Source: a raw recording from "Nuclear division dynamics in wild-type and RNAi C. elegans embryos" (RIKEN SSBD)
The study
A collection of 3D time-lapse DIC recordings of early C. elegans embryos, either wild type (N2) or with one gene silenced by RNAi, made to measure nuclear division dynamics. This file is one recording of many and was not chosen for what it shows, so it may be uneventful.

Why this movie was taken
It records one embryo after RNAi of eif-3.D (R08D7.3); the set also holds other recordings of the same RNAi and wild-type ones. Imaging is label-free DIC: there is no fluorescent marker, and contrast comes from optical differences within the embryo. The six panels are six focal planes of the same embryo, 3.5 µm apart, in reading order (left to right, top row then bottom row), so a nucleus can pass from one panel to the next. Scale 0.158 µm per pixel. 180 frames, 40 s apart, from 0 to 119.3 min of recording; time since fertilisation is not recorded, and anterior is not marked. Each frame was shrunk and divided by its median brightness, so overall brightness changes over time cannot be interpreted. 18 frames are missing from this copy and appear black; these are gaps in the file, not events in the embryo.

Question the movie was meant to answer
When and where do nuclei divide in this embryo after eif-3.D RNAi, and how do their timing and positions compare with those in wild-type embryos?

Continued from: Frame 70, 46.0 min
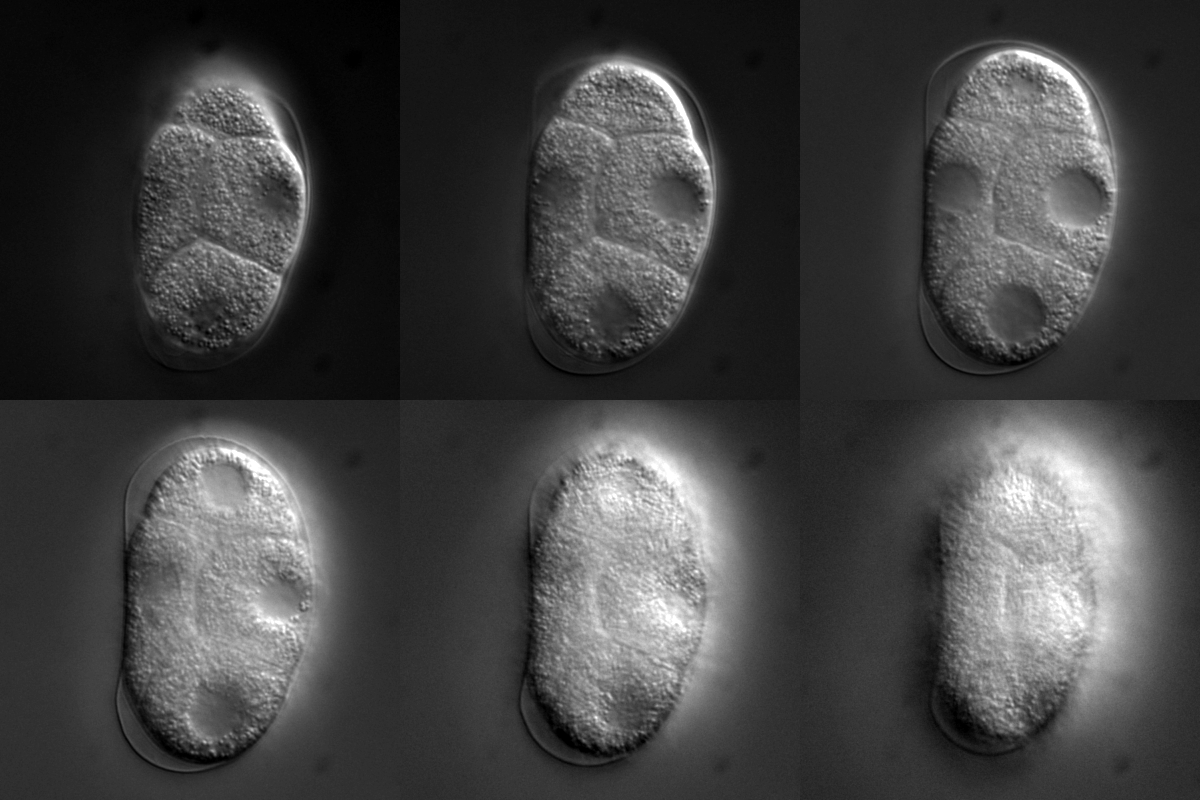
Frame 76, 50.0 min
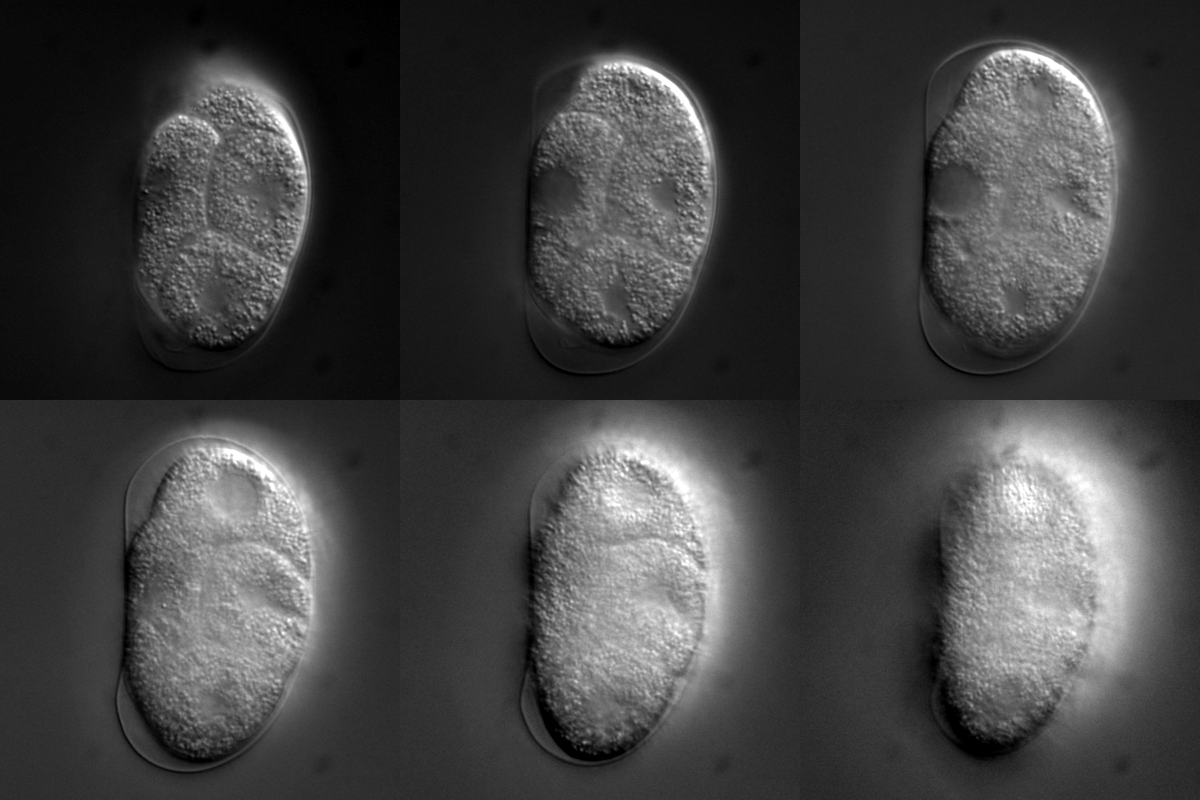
ABa and ABp are entering mitosis almost together, ahead of EMS and P2. Their large nuclei are still smooth discs at 47.3 min. By 48.7 min both are losing their sharp outlines, and at 50.0 min only smaller, irregular clear areas remain, consistent with envelope breakdown as granules close in around the forming spindles. EMS's nucleus, against its outer flank, and P2's stay round. This pairing supports the earlier cell identities. Wild-type AB daughters also divide together first, partly because they inherit more of the mitotic activators PLK-1 and CDC-25, so that early asymmetry has probably survived eif-3.D RNAi.

The mitotic cells probably stiffen their cortices and round up. ABp pushes a convex border into P2 from about 47.3 min, ABa's border becomes more symmetrically peaked, and EMS's posterior end rounds up, leaving a notch beside P2. Neither AB daughter shows a furrow. About 14 min separate the onset of AB's furrow from this breakdown, an interval to compare with wild type.

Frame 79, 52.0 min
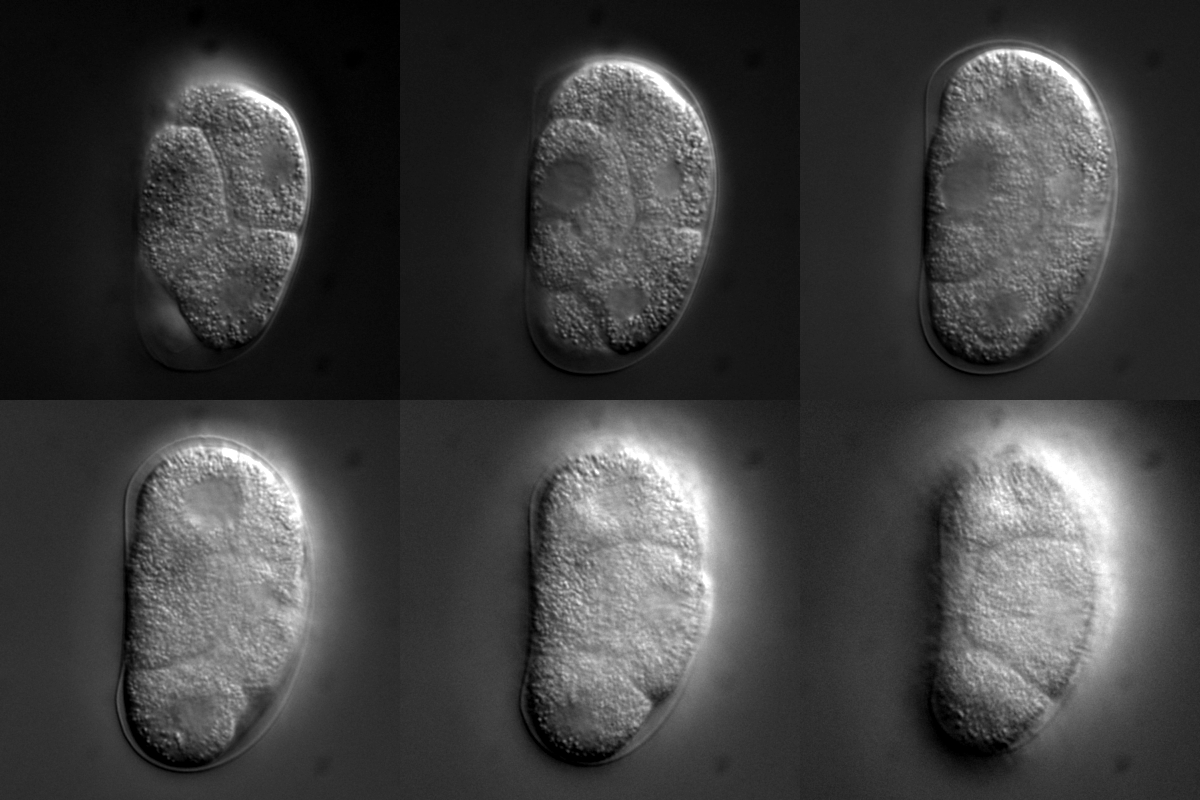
ABa and ABp enter anaphase and begin splitting into four AB granddaughters, with both spindles lying largely through the depth of the embryo. At 50.7 min each still holds a compact, irregular clear area. By 51.3 min ABa has separated clear areas in shallow and deep planes, and by 52.0 min a cleft parts its two lobes. ABp also has shallow and deep clear areas, plus a small flank notch that may be its furrow, but its cleavage is less certain.

ABa's deep daughter moves to the anterior pole and fills much of the gap beneath the shell, while the shallow one lies farther back. In wild type, these left–right spindles skew in this way, driven by chiral actomyosin flow, with left daughters ending up more anterior. The deep daughter is therefore probably ABal, suggesting that left–right symmetry breaking is under way despite eif-3.D RNAi.

EMS's nucleus stays round and shifts inward, and P2's also stays intact, so both still trail the AB pair.

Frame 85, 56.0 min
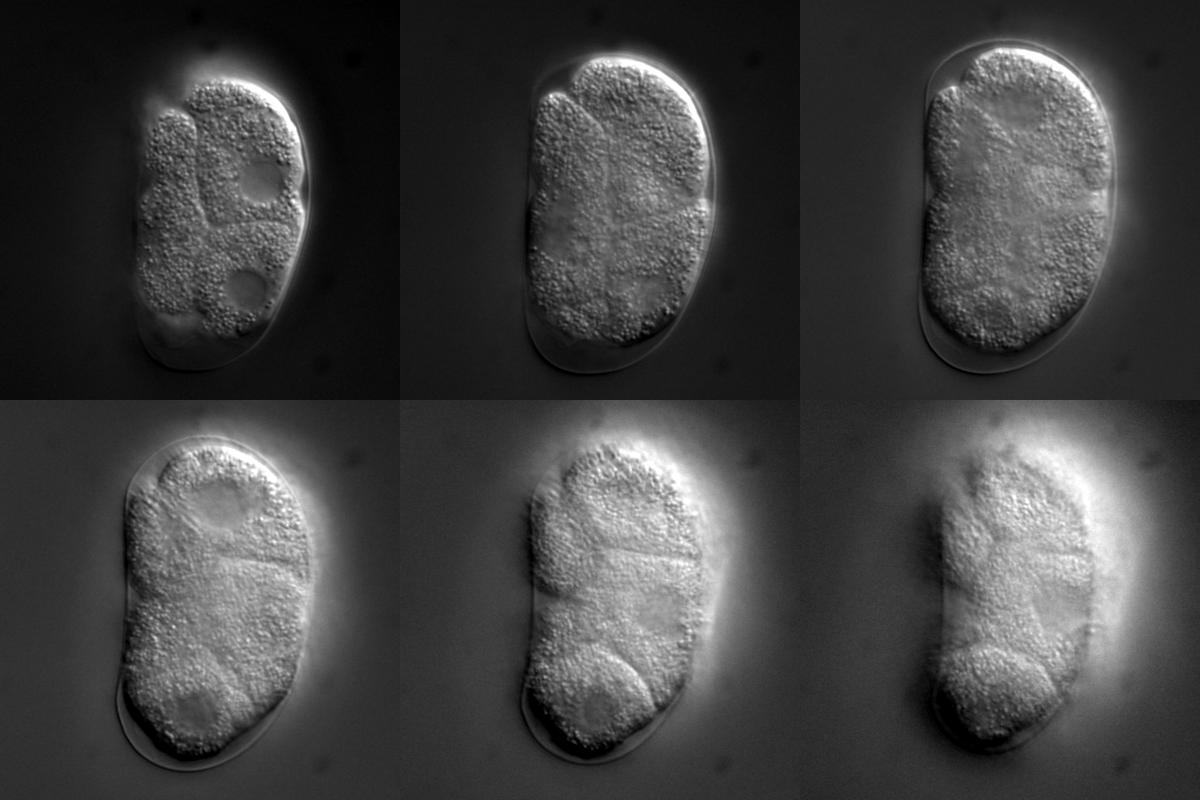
EMS is now in mitosis while all four AB granddaughters return to interphase. EMS's nucleus is still a disc at 52.7 min, fades at 53.3 min and has lost its outline by 54.7 min, consistent with envelope breakdown about 5 min after ABa and ABp. By 56.0 min EMS has stretched along the long axis, with faint granule-poor areas and an indented outer flank in several planes. This suggests late anaphase and early furrowing toward MS and E. In wild type, Wnt and Src signals from P2 help orient this spindle, so the axis fits working signalling but does not prove it.

Paired shallow and deep nuclei enlarge into clear discs in both AB lineages, confirming that ABp has also divided. Their cells relax after cytokinesis: the border bulging into P2 flattens, and the cleft between ABa's daughters closes, probably as adhesion spreads. P2's nucleus remains clear and widens, so P2 still trails EMS, as in wild type.

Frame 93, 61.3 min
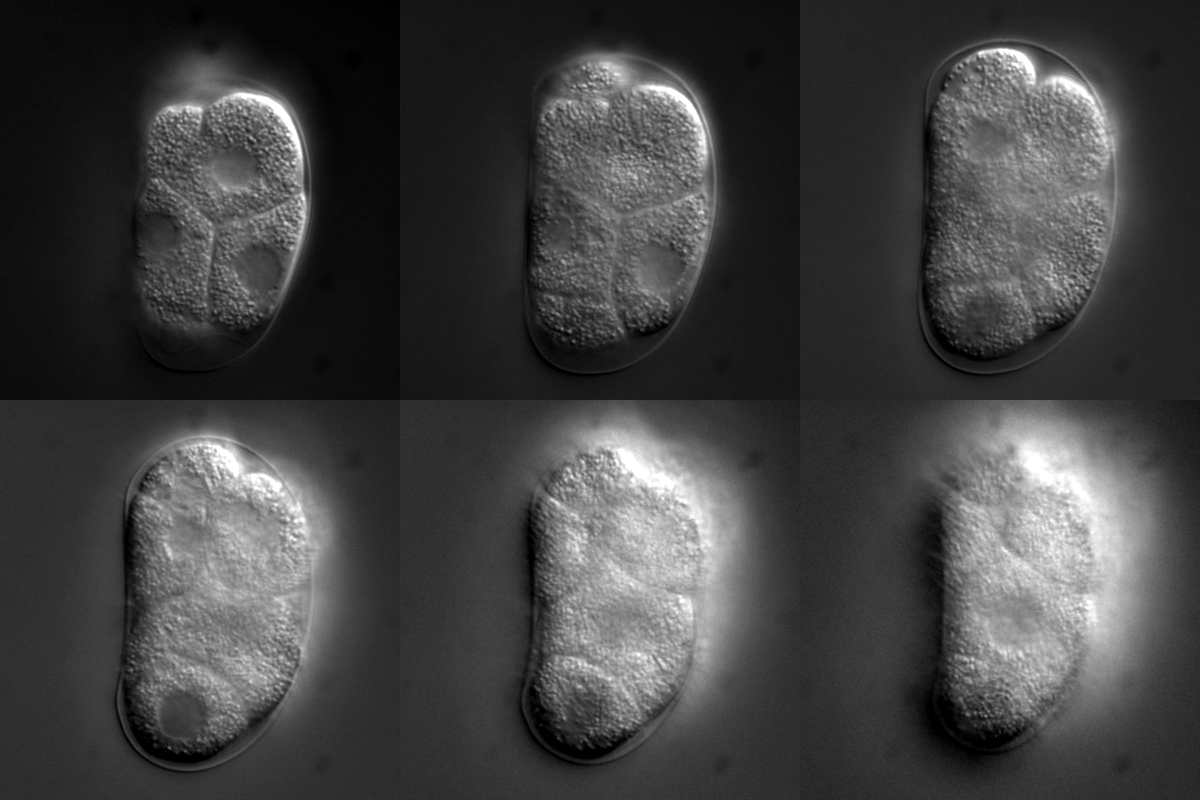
EMS and then P2 finish dividing, taking the embryo to eight cells. EMS's flank furrow sharpens at 56.7 min, and by 58.0–58.7 min a membrane separates anterior MS from posterior E; both have re-forming nuclei by about 59 min.

P2 follows roughly 4 min behind EMS. Its nucleus is still round at 56.7 min, loses its outline by 58.0–58.7 min, and a granule-poor band stretches across the cell at 59.3 min, consistent with breakdown and anaphase. A notch cuts into the posterior pole by 60.0 min and deepens into a cleft. One daughter bulges into the gap beneath the shell at the pole, while the other lies deeper and more dorsal with a clear nucleus emerging in it. By position they are P3 and C. Wild-type P2 also divides soon after EMS, so this order has survived eif-3.D RNAi.

The AB granddaughters shift as P2 cleaves. The nuclei of ABpr (shallow) and ABpl (deep) both move toward the ventral side, ABpr's also posteriorly and ABpl's anteriorly, while ABal spreads into shallower planes at the anterior pole. Movement in opposite directions at opposite depths argues against a simple tilt and fits the chiral shift of wild-type AB cells, probably driven by cortical flow and adhesion.

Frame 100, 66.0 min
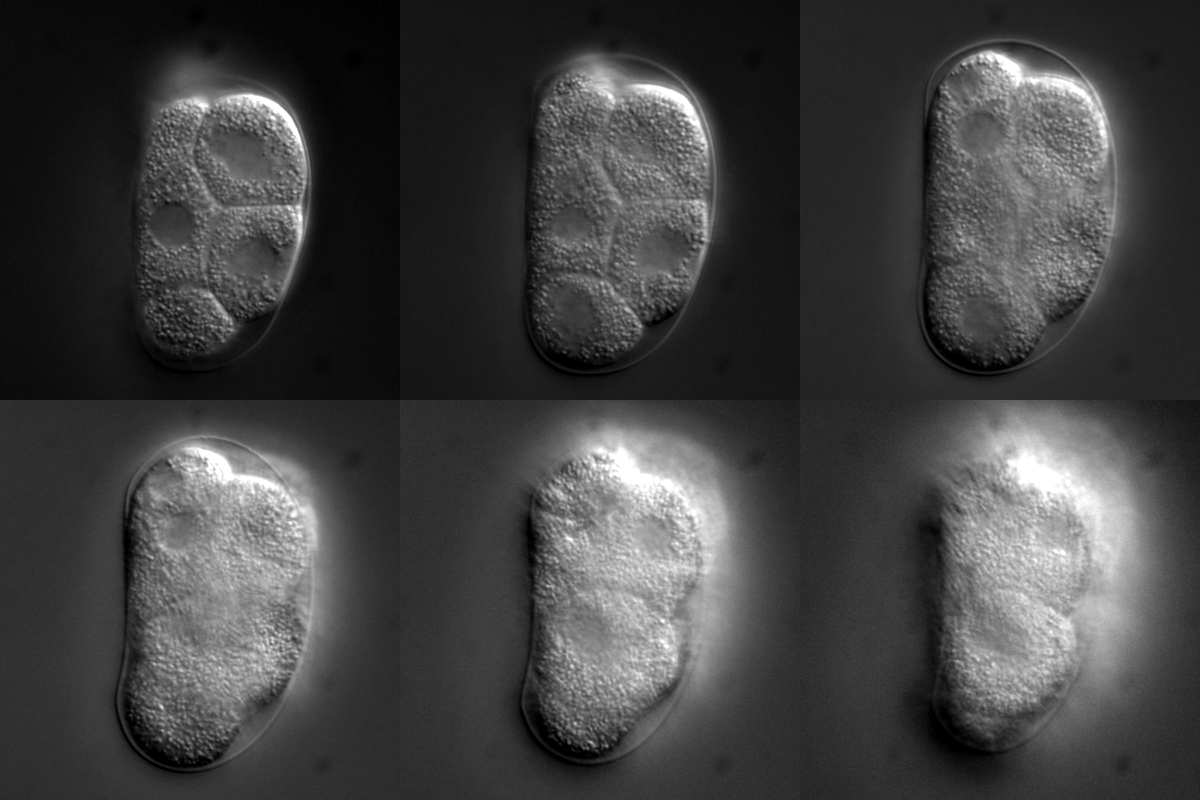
All eight cells are in interphase, sliding past one another as their nuclei grow. ABal's nucleus rises from the middle planes into shallower ones between 61.3 and 64.7 min, and the cell emerges as a rounded lobe at the anterior pole, deepening a notch beside ABar. The deep ABpl spreads anteriorly beneath it, with a domed posterior border. These opposed movements probably reflect changing cortical tension and adhesion, although some tilting of the embryo could contribute.

At the posterior pole the cleft between P3 and C stays open, confirming that P2's division is complete. C's nucleus becomes distinct in the deep planes, and P3's, much smaller, appears by about 64.7 min. P3's small size fits the unequal, PAR-dependent divisions of the germline lineage.

The AB granddaughters' nuclei enlarge most: ABpr's becomes the largest shallow disc, and by 66.0 min ABal's is broad and less sharply edged, consistent with approaching mitosis. MS's and E's nuclei stay compact and crisp, and no cell furrows. About 17 min have passed since ABa and ABp broke down their envelopes, so the faster AB clock is the one due next; eif-3.D RNAi has not equalised the lineages.

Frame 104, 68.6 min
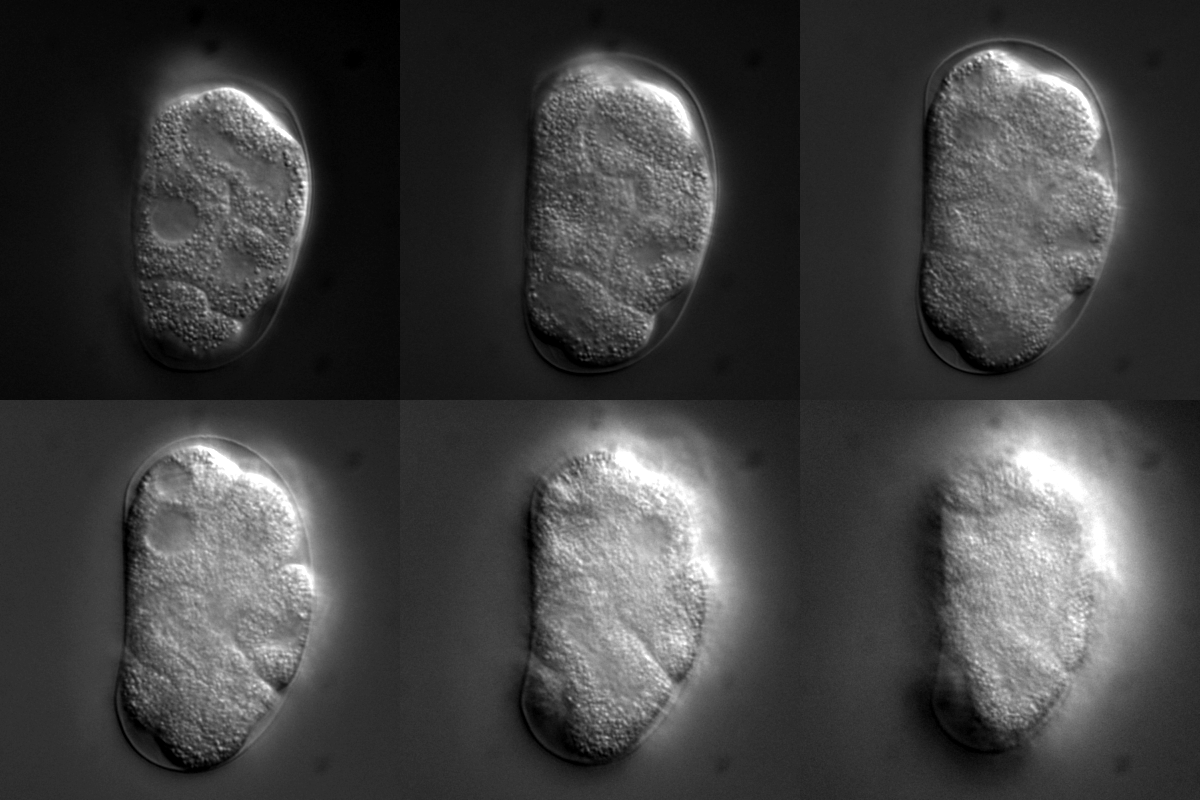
All four AB granddaughters enter mitosis within about two minutes of one another, while MS, E, C and P3 wait. ABpr's large shallow nucleus keeps its outline at 66.6 min, loses it by 67.3–68.0 min and gives way to an oblique granule-poor area, consistent with envelope breakdown and spindle formation. ABar, its anterior neighbour, and the deep ABpl lose their round nuclei too; ABpl's clear zone becomes oblique and elongated. ABal's nucleus fades by about 67 min; the cell then pulls from the anterior shell and gains notches by 68.6 min, probably early furrowing. Lobes and clefts also deform the dorsal flank beside ABar and ABpr, probably from cortical rounding.

The four P1-lineage nuclei remain: MS's and E's are round discs near the ventral flank, C's lies deep on the dorsal side and P3's small one at the posterior pole. The embryo therefore splits cleanly into a dividing AB group and a waiting P1 group. In wild type this reflects unequal inheritance of mitotic activators and lineage-specific cycle lengths, so that control appears intact after eif-3.D RNAi. This breakdown follows that of ABa and ABp by about 18 min, similar to the interval before it, so the AB clock has barely slowed between rounds.

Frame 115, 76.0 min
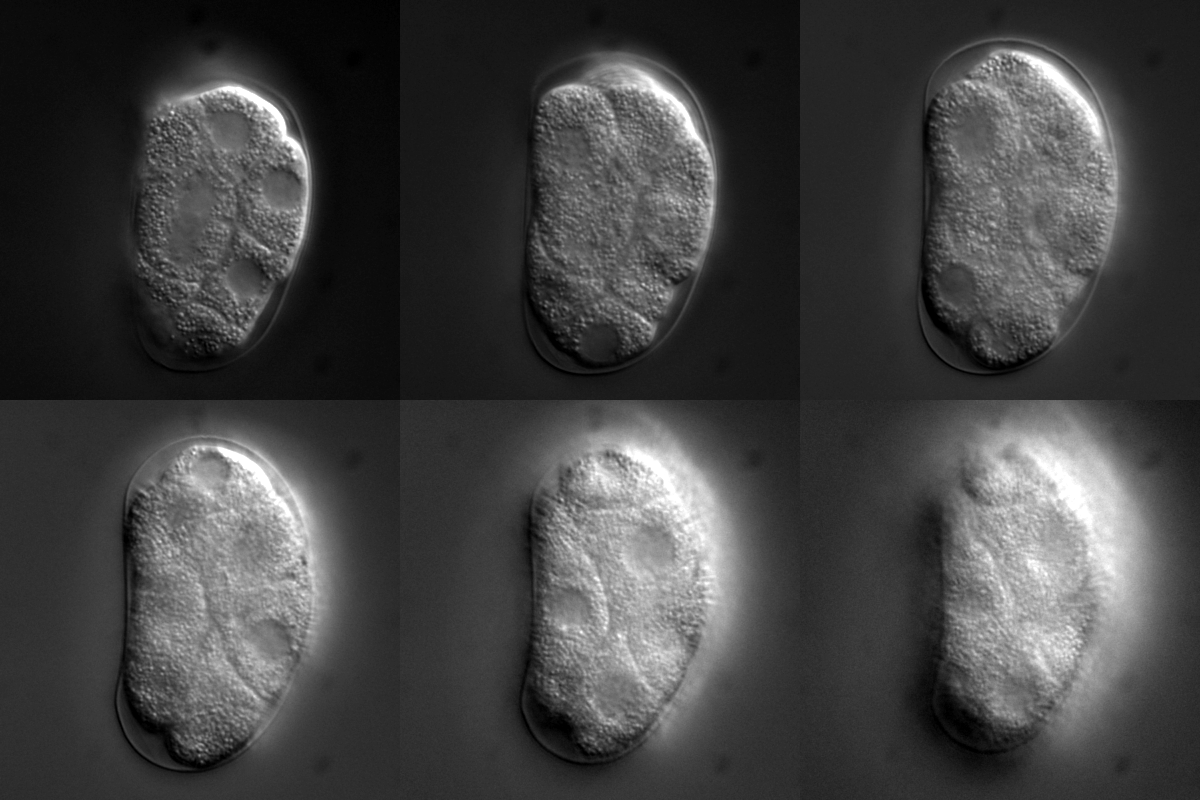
The AB round finishes, bringing the embryo to about 12 cells, and MS enters mitosis. By 70.0–71.3 min new borders separate daughters within the four AB cells, and by 72.0–73.3 min their nuclei are clear discs that keep enlarging as import resumes. The flank clefts largely smooth, probably because cortical tension falls and adhesion spreads.

Eight AB descendants now sit with four undivided P1-lineage cells. These four occupy the posterior pole, the deep dorsal side and the ventral flank: P3, with a small nucleus at the pole; C, deep and dorsal; and E and MS along the ventral side. The arrangement matches the wild-type 12-cell stage and keeps the axis set by the first cleavage.

MS's large shallow nucleus stays round until 73.3 min, then softens into an irregular area stretched along the long axis by 76.0 min, consistent with envelope breakdown and spindle elongation. E's nucleus, more posterior and deeper, is broadening and losing its crisp edge by 76.0 min, so E is probably next. MS's breakdown, 7–8 min after the AB group's, shows that lineage timing persists despite eif-3.D RNAi.

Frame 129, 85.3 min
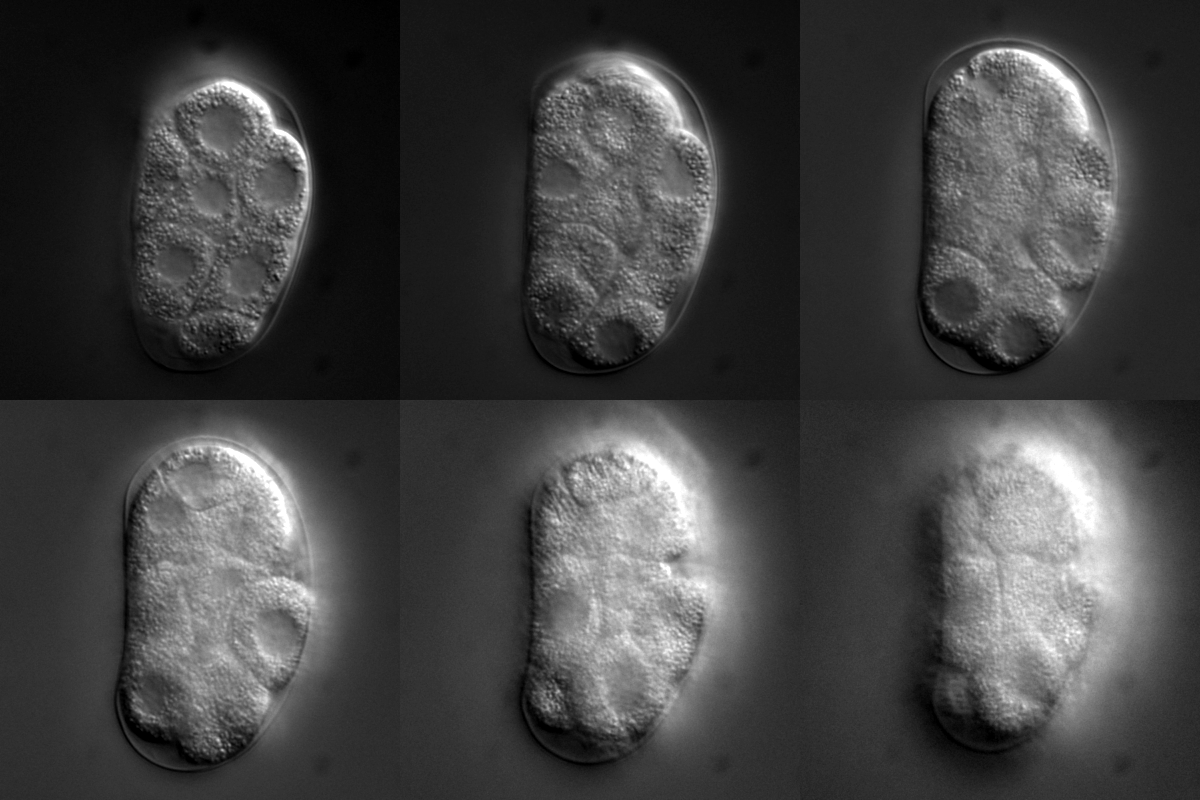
The embryo's MS, E and C cells divide one after another while the AB descendants stay in interphase. MS furrows at 77.3 min and has separate daughters by 79.3 min; their nuclei then enlarge, confirming that its earlier elongation was mitosis. E, just posterior to it on the ventral flank, loses its nuclear outline by about 77 min, and by 79–81 min two new nuclei have formed in its place. One is shallow and slightly more anterior, the other deeper and slightly more posterior, probably Ea and Ep. The large deep cell, probably C, keeps its nucleus until 79.3 min, loses it by 80.6 min and has a transverse boundary by 84.0 min. The polar cell, probably P3, keeps its nucleus and shows no division.

This MS-then-E-then-C order resembles wild type and suggests that lineage-specific cell-cycle control persists despite eif-3.D RNAi. The slower cells' position supports their pole as posterior.

Meanwhile, AB nuclei become large, sharp discs, and several cells bulge apart, probably through rising cortical tension. Their last breakdowns were about 17–18 min ago, so another AB round may be close.

